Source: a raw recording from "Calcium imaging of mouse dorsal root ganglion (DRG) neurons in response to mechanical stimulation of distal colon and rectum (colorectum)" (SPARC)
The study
The authors remove the mouse colorectum with its spinal nerves and T12 to S1 DRGs still attached, keep them in Krebs solution at 32–34°C, and stimulate the colorectum mechanically and then chemically while imaging one whole ganglion. The collection was made to characterize the chemosensitivity of colorectal afferents and where their cell bodies lie.

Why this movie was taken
It is one recording of many, not chosen for what it shows: L5 DRG, mouse 20200910, saline group. The file name indicates graded colorectal distension (15 to 60 mmHg). VGLUT2 sensory neurons express GCaMP6f (brighter when calcium rises); few of a ganglion's neurons serve the colon. Left: widefield fluorescence, reduced in size. Right: the same field aligned, showing each spot's rise over baseline relative to its surroundings (black none, white 6%), lightly smoothed. The right panel hides field-wide changes; focus shifts, movement or debris can light it up, and moving rings or crescents are probably dust. 106 frames, 1 in 2 kept, so brief events can be missed. Frame times, stimulus onsets and scale are unknown.

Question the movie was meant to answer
Do any neurons in this ganglion change their calcium signal during colorectal distension, and if so, which and when?

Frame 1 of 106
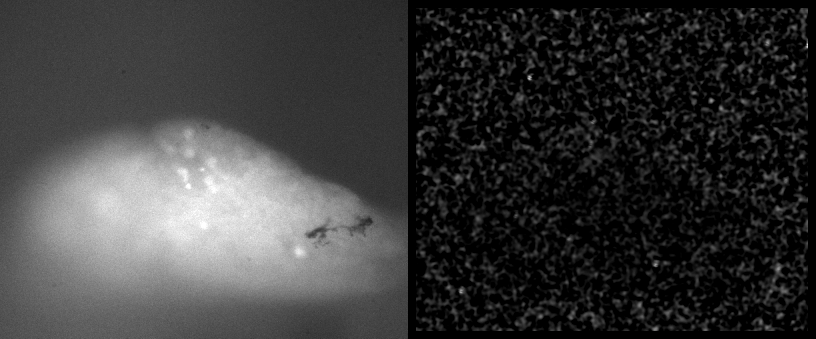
The L5 dorsal root ganglion holds the cell bodies of sensory neurons whose axons reach peripheral targets and the spinal cord. Most L5 neurons normally serve the hindlimb; in mice, colorectal afferents concentrate mainly in lumbosacral (L6-S1) and thoracolumbar ganglia, so few or no responders would be unsurprising here. When distension stretches the gut wall, mechanosensitive endings depolarize and fire. Spikes that travel up the axon and invade the soma open voltage-gated calcium channels, and the calcium entering binds GCaMP6f and brightens that cell. The experiment asks whether graded pressure recruits any such somata, and which.

At the start the ganglion appears to be at rest. A cluster of round somata near its upper margin, and a lone one toward the tapering end, stand out from a diffuse glow of out-of-focus neurons and neuropil. Their steady brightness could mean strong GCaMP6f expression, raised resting calcium, a superficial position or injury from dissection; it is not evidence of firing. The response map supports quiescence: it shows only fine noise, with isolated specks both on and off the tissue and none matching the bright cells. The dark branching patch is probably pigmented cells on the capsule, which would mask neurons beneath.

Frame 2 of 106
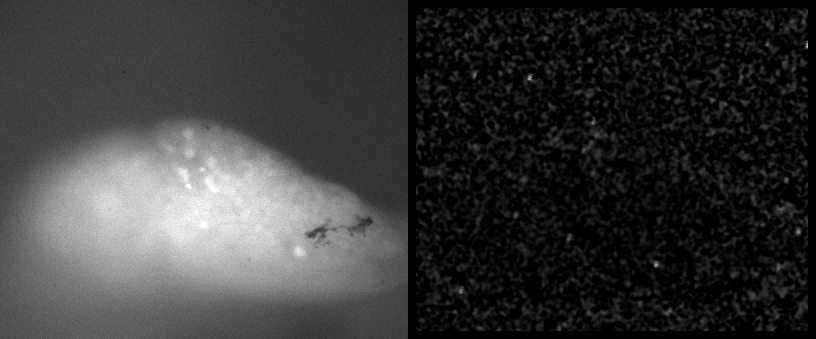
The ganglion's neurons remain at rest, with no soma showing a calcium rise that stands clear of noise. The bright cells of the upper cluster and the lone one near the tapering end keep the same brightness, which fits steady GCaMP6f expression or resting calcium rather than a fresh burst of spikes.

The few sharp points that persist in the response map are probably not neurons: the strongest lies off the tissue, and it and two others coincide with small dark specks in the fluorescence image, so they are best read as debris shifting slightly against the aligned tissue. Faint glints beside the upper cluster are tiny and no rounder than the noise; a small movement of bright cell edges could produce them, so I would not call them activity unless they grow into a soma-sized signal. Nothing yet indicates whether distension has begun.

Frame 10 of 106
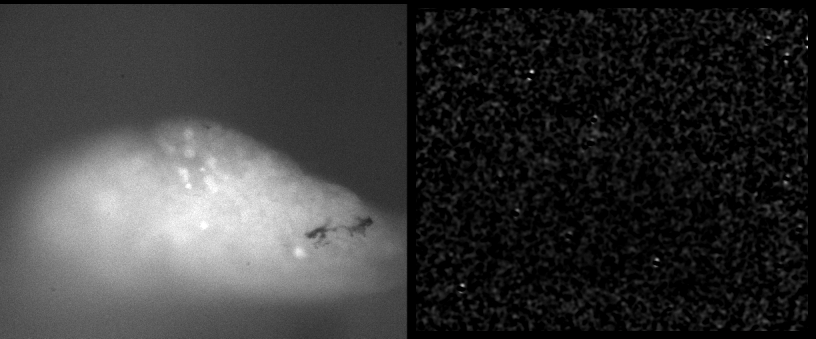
The ganglion's neurons stay quiet, and what changes over this interval is the ganglion's position. No soma brightens: the upper cluster and the lone cell near the tapering end hold steady, and the response map gains no patch of cell size or shape.

The ganglion does not drift steadily. It sits still for the first frames, moves most of the way within about two frames (5 and 6), then creeps a little further and slows. The sharp specks, on and off the tissue alike, turn into close pairs split along the same direction, while the small dark specks in the fluorescence image shift together against the stationary ganglion. That fits dust fixed in the optics, displaced when the image is realigned to moving tissue, so the tissue rather than the debris is what moves. The glints beside the upper cluster split the same way, which weakens any case for firing there.

A quick step followed by slowing creep is what elastic tissue does under a new, sustained load. A tug through the attached nerve as the colon fills could supply it; a sudden bath disturbance could too, so one step does not yet show that distension has begun.

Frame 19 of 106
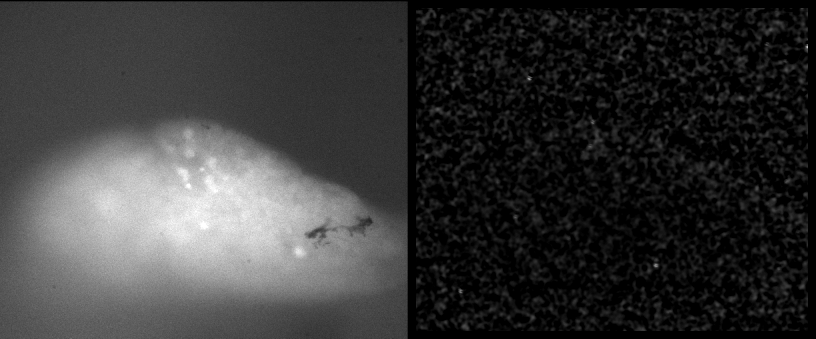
The ganglion's neurons remain quiet; what changes is the tissue's position, which steps back abruptly after holding its offset for most of this interval. The paired specks keep their spacing until just before the current frame, then collapse into single, fainter points, while the dark specks jump together against the realigned ganglion. This fits the tissue moving back toward its baseline position and supports the earlier reading of dust fixed in the optics.

A sudden step rather than a slow slide argues against gradual settling. A tug through the attached nerve as the colon or its tubing moves is possible, as is a bath disturbance, but neither can be tied to a pressure step here.

The glints beside the upper cluster fade with the same step, as expected if shifting cell edges made them. Only a weak haze remains there, no stronger than the noise, and neither those somata nor the lone cell brighten. There is still no distension-responsive neuron to report.

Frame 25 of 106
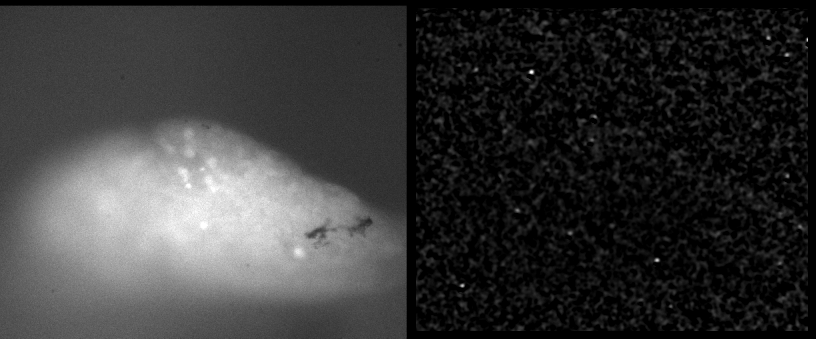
The ganglion finishes its return, rests briefly near its baseline position, then shifts again and further, while its neurons still show no calcium rise. The rest lasts only a few frames. The tissue then moves over about three frames, when the dark specks slide together against the realigned ganglion, and reaches an offset roughly 1.4 times the first one. The response map's sharp points brighten at the same moment, on and off the tissue alike, as expected where dust has moved off spots it shaded at baseline. The few new points over the ganglion are equally small and appear with the shift, so they are probably not somata.

A faint haze lies along the margin of the tapering end through the rest and fades as the tissue moves. It follows the tissue border rather than any cell, so a small change in the tissue's position, tilt or focus is likelier than firing in axons or somata.

The upper cluster and lone cell stay steady. A second, larger displacement after a short rest is what a second, stronger distension pulling on the nerve would produce, but two steps alone cannot establish that.

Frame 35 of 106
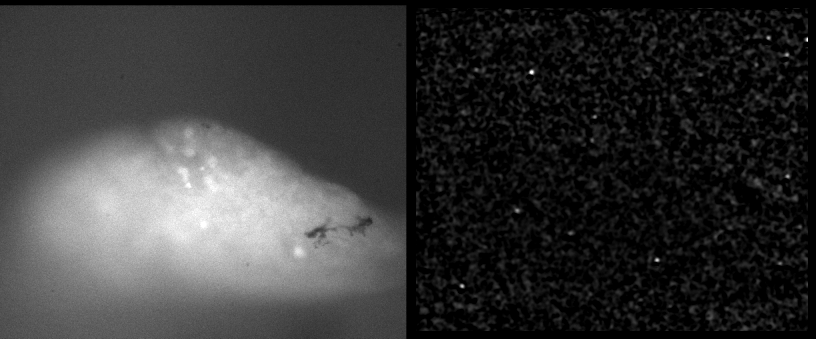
The ganglion's neurons stay at rest, and the tissue holds the displaced position it reached at the end of the last interval. The dust points remain in place on and off the tissue, so whatever moved the ganglion was followed by a stable offset, not continued sliding. A sustained pull through the nerve from a held colon could do this, as could simple resettling, but neither identifies a distension step.

In the current frame a faint patch appears at the margin of the tapering end, beside an unusually dark area. It lies near where the earlier haze was, barely exceeds the noise, and has no round, cell-like outline. A brighter and darker pair on the tissue border fits a slight tilt or focus change better than calcium entering a soma, though a single frame cannot settle it. The upper cluster and the lone cell do not brighten, so no distension-responsive neuron can be named yet.

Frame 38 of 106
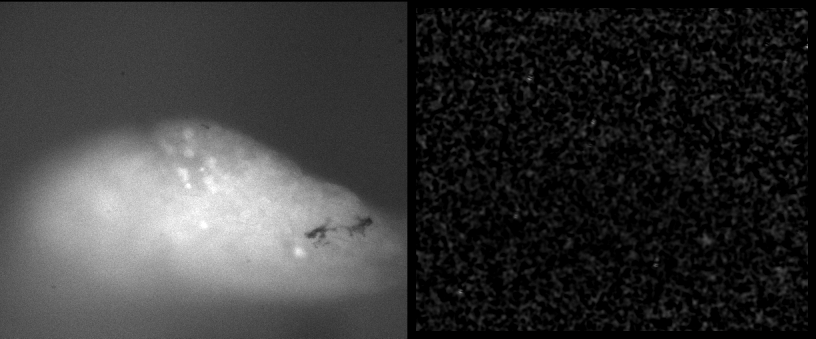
The ganglion steps back most of the way toward its baseline position, and a possible neuronal calcium rise emerges for the first time. The dust points weaken and nearly vanish together as about three quarters of the offset is lost in a single frame. This hold lasted about as long as the first and reached further, so two equal holds of rising size now favour stepped pressure on the colon, transmitted through the nerve, over chance resettling.

A faint, roughly soma-sized patch appears beside the lone bright cell, about one cell diameter away. It is barely suggested at first, becomes clear while the tissue is still held in place, and persists in the current frame after the tissue has stepped back. Because the rise begins before the movement, the step cannot have started it. A neuron next to the lone cell may be loading with calcium as spikes invade its soma. The rise is only about 1 to 2% and little above noise, and other spots fluctuate as strongly, so it is a candidate to follow. The upper cluster stays quiet. If the holds are distensions, this cell brightens late in one and across its release, which is not the usual timing of a pressure-coding afferent.

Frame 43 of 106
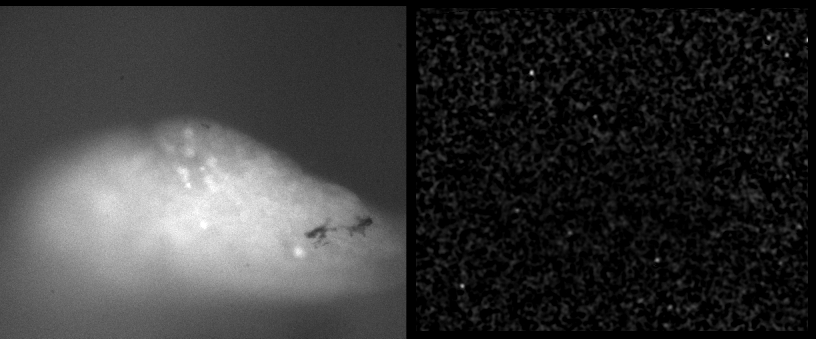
The candidate rise beside the lone bright cell does not develop into a sustained response. The patch lasts one frame more, fades by the next and does not return, while the lone cell and upper cluster hold steady. A few spikes could give a short GCaMP6f transient like this. It begins before the tissue stepped back and outlasts that step, so position alone does not explain it; it remains weak and unconfirmed.

The ganglion meanwhile rests close to its baseline position for about five frames, creeping slightly, and then jumps in the current frame. The dust points brighten and dim during the rest with less than a speck's width of movement, and extra points appear with the jump. The new offset is already larger than the last, and this outward step follows the previous one by about the same interval as that followed the first. A rhythm of growing steps is hard to explain by settling and fits successive distensions pulling through the nerve.

During the rest, haze gathers along the upper margin of the tapering end and a thin curved line forms beside the pigmented patch. Signal following tissue edges suggests slight tilting or stretching rather than firing in somata.

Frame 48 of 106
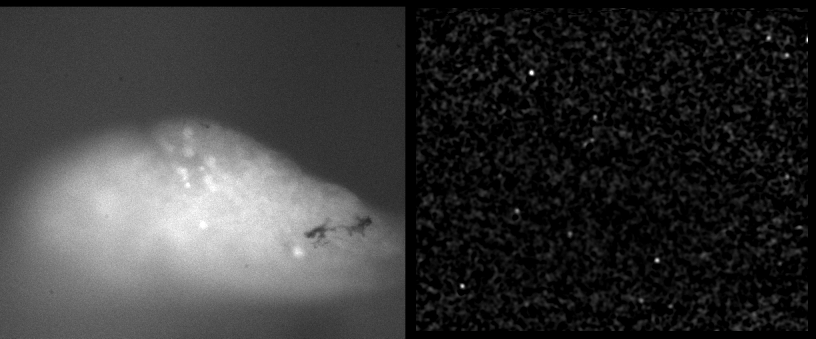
The ganglion's neurons stay quiet, and the tissue holds the displaced position it jumped to at the end of the last interval, the largest offset so far. The dust points, on and off the tissue, keep their places, so the ganglion is under a steady load. A maintained pull through the nerve from a distended colon is now the likeliest cause, since this is the third step and each has gone further than the one before.

The thin curved line beside the pigmented patch returns early in the interval, then fades while the offset persists. It traces the edge of the dark pigment rather than a round soma, so a brief tilt or slight stretch of the capsule is likelier than calcium entering a cell or axon. A new point near the tapering end stays small and lies just beyond the tissue margin, so it is probably dust.

The earlier candidate beside the lone cell does not reappear, and the few glints at the upper cluster remain far smaller than somata. If the colon is being held distended here, no visible neuron responds with a sustained calcium rise.

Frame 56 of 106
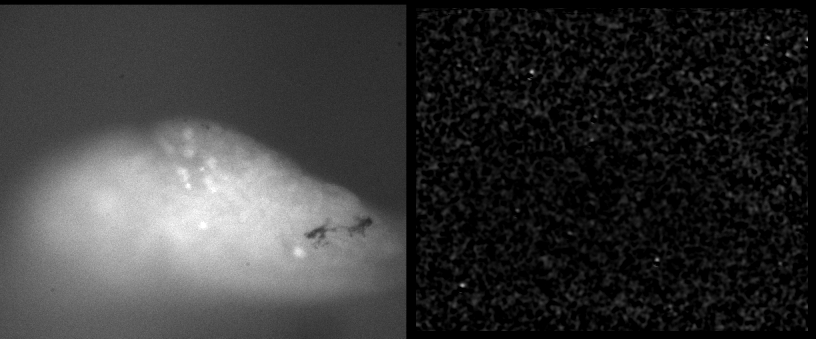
The ganglion's neurons stay at rest, and the tissue leaves its held position only at the end of the interval. The dust points stay sharp and in place until just before the current frame, then dim together, and the strongest breaks into a close pair, as the tissue begins to return toward its baseline position. This third hold lasted about 13 frames, like the two before it, and reached furthest. Equal holds of increasing size are not what a bath disturbance or resettling would give. They fit graded distension, with the filled colon pulling harder on the nerve at each step and now being released, although no pressure trace confirms it.

No soma gains calcium during the hold or at the step. The upper cluster and the lone cell near the tapering end keep their brightness, the earlier candidate beside the lone cell stays absent, and the remaining texture over the tissue is no stronger than that outside it. If the hold was a distension step, any responding neurons were too deep, too weak or too brief to detect here, or this ganglion contains none in view.

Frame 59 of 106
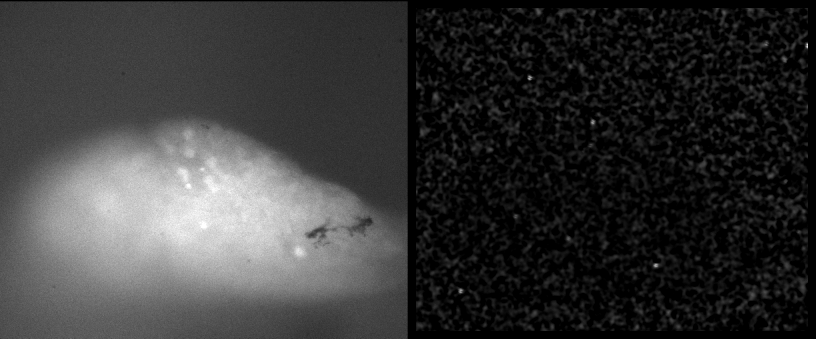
The ganglion's neurons remain at rest while the tissue finishes the return that began at the end of the last interval, then rests close to its baseline position. The dust points dim in the first frame after the step, then sharpen again slightly to the other side of where they were, and stay there through the current frame, on and off the tissue alike. About four fifths of the displacement is lost within two frames, and a small offset remains. Recovery that is quick but incomplete fits elastic tissue and nerve released from a pull, as when the colon empties after a distension step; it also matches the return from the hold before.

No soma-sized calcium rise accompanies or follows the move: the upper cluster and lone cell hold steady, and the earlier candidate beside the lone cell stays silent. The mechanical disturbance at the ganglion thus does not itself evoke a detectable response, and no distension-responsive neuron can be named.

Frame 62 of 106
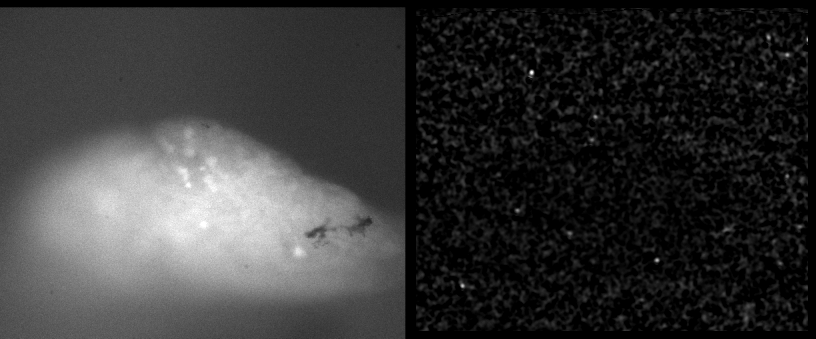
The ganglion moves again, in two quick steps after a brief rest, while its neurons show no calcium rise. The dust points stay put at first, then split or jump as the tissue starts to move. They sharpen at a new offset in the current frame, joined by fainter ones on and off the tissue, and the ganglion already lies slightly further out than in the previous hold. This fourth outward move comes about 19 frames after the third, the same interval that separated the earlier ones. A renewed and stronger pull through the attached nerve, as at the next distension pressure, is therefore the likeliest cause.

With the second step, a faint smear appears at the pigmented patch, close to where the thin curved line formed during an earlier jump. Its return with displacement supports the earlier reading: dark pigment edges are probably shifting or tilting slightly, rather than a soma or axon loading with calcium.

The upper cluster and the lone cell hold steady so far, and the earlier candidate beside the lone cell stays silent, so there is still no distension-responsive neuron to name.

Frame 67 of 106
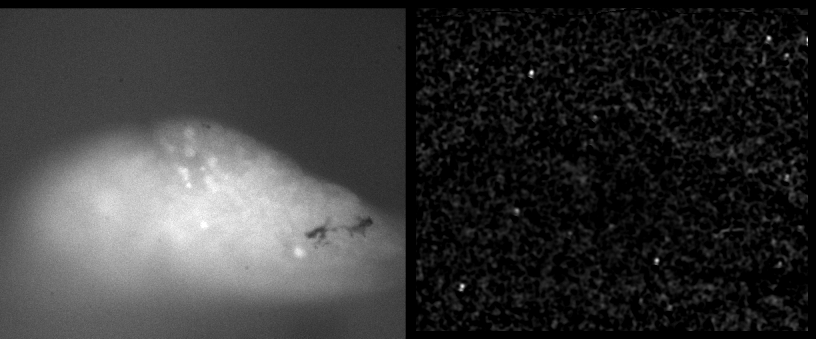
The ganglion settles into the largest displacement of the recording so far, and its neurons show no clear response. The tissue completes its outward move in the first frame, at about twice the offset of the first hold, then stays put. The main dust points remain strong on and off the tissue, so the load is steady. If this is the strongest distension yet, afferents with high thresholds would be recruited now.

The smear at the pigmented patch sharpens early in this interval into a thin line and is still present in the current frame. It follows the edge of the pigment, so a maintained shift or slight stretch of the capsule is likelier than calcium in an axon.

In the current frame a faint, diffuse haze lies beside the upper cluster. Its timing, a few frames after the step, would suit a response, but the rise is only about half a percent and has no clear soma outline, so it is only something to follow. The cluster's bright cells and the lone cell change by no more than about 1%, leaving no identifiable distension response.

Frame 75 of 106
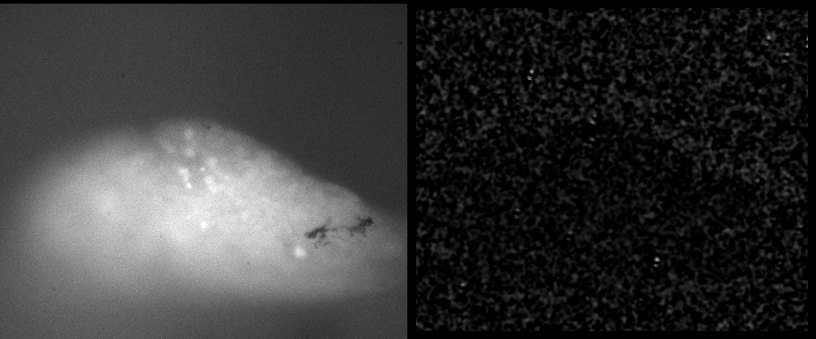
The ganglion stays displaced for most of this interval, then steps back toward its baseline position in the current frame, and no neuron gives a convincing response. The dust points hold their places until that step, then dim and split into close pairs together, on and off the tissue. The hold again lasted about 13 frames, as expected if each is one timed distension.

The haze beside the upper cluster persists briefly and fades without forming a soma outline, so it does not support firing there. The thin line at the pigmented patch weakens over the same frames, while the hold continues.

The lone cell is about 1% brighter late in the hold than during the preceding rest, glows faintly in the response map, and dims as the tissue is released. A weak calcium rise sustained by pressure could do this. Bright cells of the upper cluster, however, brighten or dim by similar amounts in the displaced position, so a change in focus or alignment is the likelier cause.

A faint band also develops along the upper margin of the tapering end, with a dark strip just inside it, and weakens at the step. Paired brightening and darkening along the border suggests slight tilt or focus change, probably from tension on the tissue, rather than calcium entry. No distension-responsive neuron can be named.

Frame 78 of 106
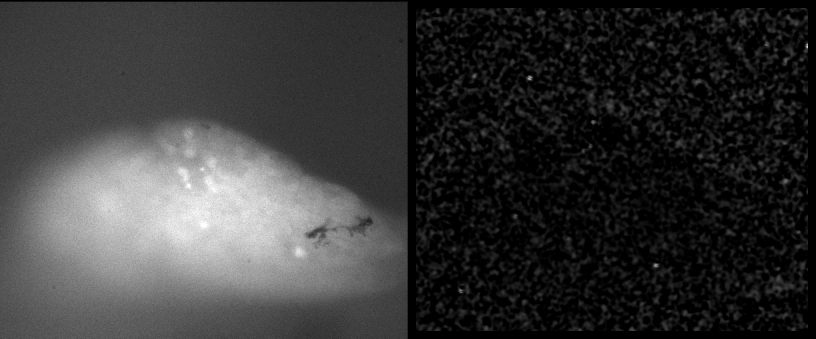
The ganglion completes its return by a short glide, and its neurons stay at rest. In each close pair of dust points, signal passes from one partner to the other over successive frames until a single point remains in the current frame, on and off the tissue alike. The tissue thus comes to rest near its baseline position, with less than a fifth of the displacement left, much as after the two previous holds. Fast recoil followed by a slowing glide is what stretched nerve and connective tissue do when a pull is released, so tension easing as the colon empties is the likeliest cause.

The band along the upper margin of the tapering end fades, while a very faint haze lies near its lower margin. A similar haze was present in earlier rests, so it probably marks the position or shape this end takes when the pull is off rather than calcium entry. The upper cluster shows no rise, the lone cell is back to its resting brightness, and the earlier candidate beside it is silent, so if this was a pressure release, no off-response is detectable either.

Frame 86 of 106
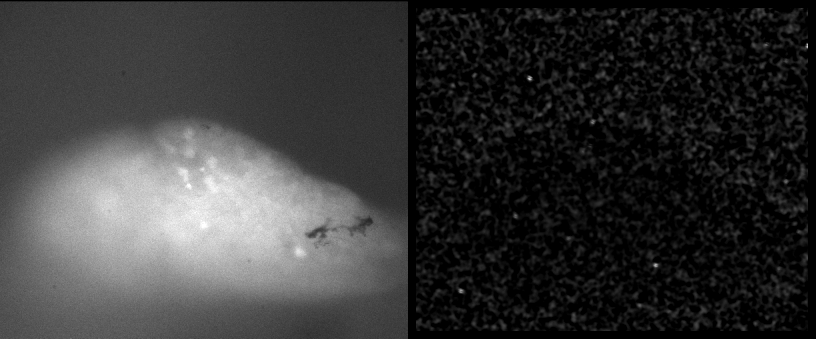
The ganglion's neurons stay at rest, and the tissue stays close to the offset it reached at the end of the glide. The main dust points keep their places on and off the tissue, with only slight changes in strength, so at most the ganglion creeps a little and makes no new step. If the glide reflected tension easing in the attached nerve, that tension has now probably levelled off; a settled bath would look the same.

The very faint haze near the lower margin of the tapering end flickers and is no longer distinct in the current frame. It never took on a soma outline, so it gives no support for a delayed calcium rise, and is too weak to count as firm evidence of tilt either.

The upper cluster and the lone cell hold steady, and the earlier candidate beside the lone cell stays silent. The distension question still has no responding neuron to name.

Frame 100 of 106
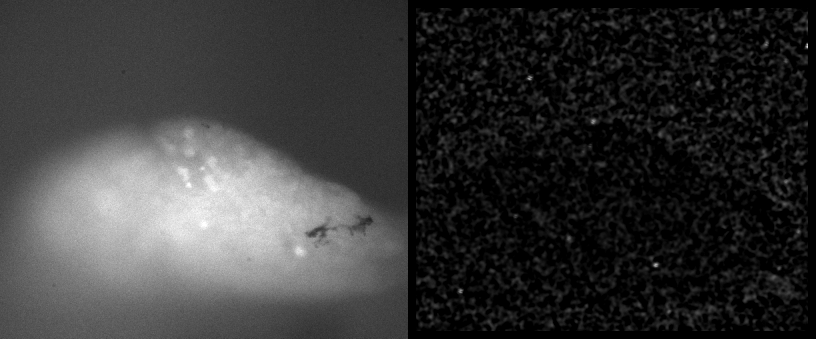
The ganglion's neurons stay at rest, while the tissue creeps slightly closer to its baseline position. A faint haze flickers along both the upper and lower margins of the tapering end from early in the interval and is still present in the current frame. Haze on these borders also appeared in earlier rests, when the tissue was not displaced, so it probably reflects the position and shape this end takes as tension in the attached nerve eases, with a little defocus or imperfect realignment adding to it. Calcium entering axons is less likely, because the signal follows the margins and neither forms a soma outline nor fills the tissue between them.

The dust points keep their positions to within a very small shift, and no further outward step comes although the earlier interval between steps has passed, so the series of displacements has probably ended. The upper cluster and lone cell hold steady, and the earlier candidate beside the lone cell stays silent, leaving no distension-responsive neuron to name.

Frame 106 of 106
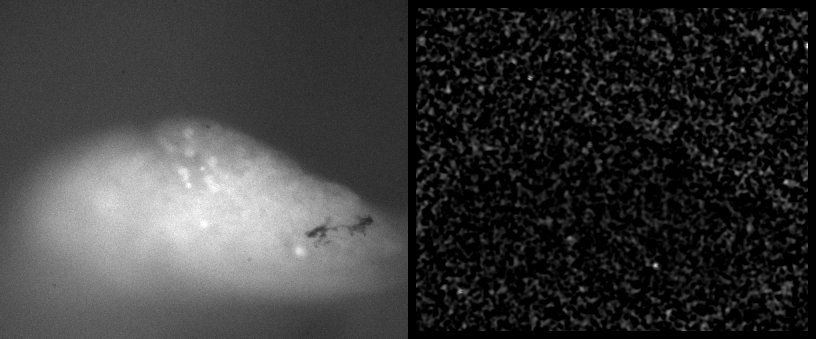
The ganglion's neurons remain at rest to the end of the recording. The faint haze along the tapering end's margins persists and just before the end seems to reach further up the upper border, still following the tissue edge, as expected from a slight shape or focus change rather than somata loading with calcium. In the current frame it is hard to separate from graininess that rises on and off the tissue alike, probably because smoothing has fewer frames to average at the end, so neither recovery nor firing can be read from it. The main dust points hold their places, so the ganglion makes no further step.

Across the recording the ganglion was displaced four times, in equal holds of growing size that were probably the distension steps, yet no soma rose with them convincingly. The brief patch beside the lone cell came late in the second hold and did not recur in the stronger ones, and the lone cell's 1% change in the last hold is more likely optical. This focal plane therefore identifies no distension-responsive neuron. That fits the sparse supply from L5, which held only 0.9% of 791 colorectal afferents recorded in L5 to S1 ganglia in a similar preparation (PMC6513768), but neurons out of focus, or with weak or brief responses, could be missed.

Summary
When distension stretches the colon wall, mechanosensitive endings fire. Spikes reaching a soma in the ganglion admit calcium, which brightens GCaMP6f. Here the L5 neurons in focus stay almost entirely quiet: the bright upper cluster and the lone soma near the tapering end change by only about 1% between frames 1 and 106. The one brief candidate, a faint patch of about soma size beside the lone cell, rises 1 to 2% around frames 36–39, is gone by frame 40 and does not recur.

The ganglion's position changes far more than its calcium, and in a regular pattern. It is displaced four times, for about 13 frames each: frames 5–18, 24–37, 43–55 and 62–74. Outward steps come 18–19 frames apart and grow in the ratio 1 : 1.4 : 1.7 : 2. Between them the tissue recoils most of the way, and after the last it creeps back close to its start. The moving dust points report these displacements. Faint haze along the tapering margins changes with position and is probably tilt, focus or shape change rather than calcium.

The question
No neuron in this focal plane can be identified as responding to distension. The four graded holds are very probably the four pressure steps, pulling on the ganglion through the nerve, so the answer is more than a blank: the visible somata were watched through what look like all four distensions and none gave a clear, sustained rise. The patch beside the lone cell began late in the second hold, before the tissue moved, and lasted through the release, but failed to recur at larger displacements, so it is weak evidence for pressure coding. The lone cell itself was about 1% brighter in the fourth hold and dimmed at release; other bright cells changed by similar amounts in either direction, so this is probably optical.

The negative result applies to this plane, not to the ganglion. A second recording of the same field at another focus (20200910_L5_Lyr1_distend1) shows the same four displacements, and there one neuron rises by 4–5% within a few frames of the start of the fourth hold, then decays. At the same place in the present movie nothing distinct appears, probably because that soma is out of focus. Deep, weak or very brief responses could still be missed, and there is no pressure record. Scarcity is expected: in a similar preparation L5 held only 0.9% of 791 colorectal afferents from L5 to S1 (PMC6513768).

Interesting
1. The ganglion may be its own pressure gauge. Its displacement forms a four-step staircase that repeats almost identically in the second recording, and the published protocol used four 5-second steps of 15, 30, 45 and 60 mmHg (PMC6513768). I am confident of the staircase and fairly confident of its cause. Recording pressure alongside ganglion position, and repeating with the nerve slackened or pinned, would test it. If confirmed, position could date stimuli in recordings that lack onset times.

2. The neuron in the other focal plane responds only at the largest displacement, as a high-threshold afferent would. All seven L5 afferents in the published survey were high-threshold (PMC6513768). One cell in one run is thin evidence. Repeated staircases at that focus would test its threshold, and a volume scan would show how many responders single planes miss.

3. A few somata are steadily bright. At the other focus these blur and a different group becomes sharp, so which cells stand out depends partly on depth; greater GCaMP6f expression or high resting calcium after injury may add to it. Ratiometric calcium imaging, a viability dye and brief nerve stimulation could separate these.

4. A dark branching patch, probably melanocytes in the capsule, could hide neurons beneath. Brightfield imaging and melanocyte markers would test its identity.

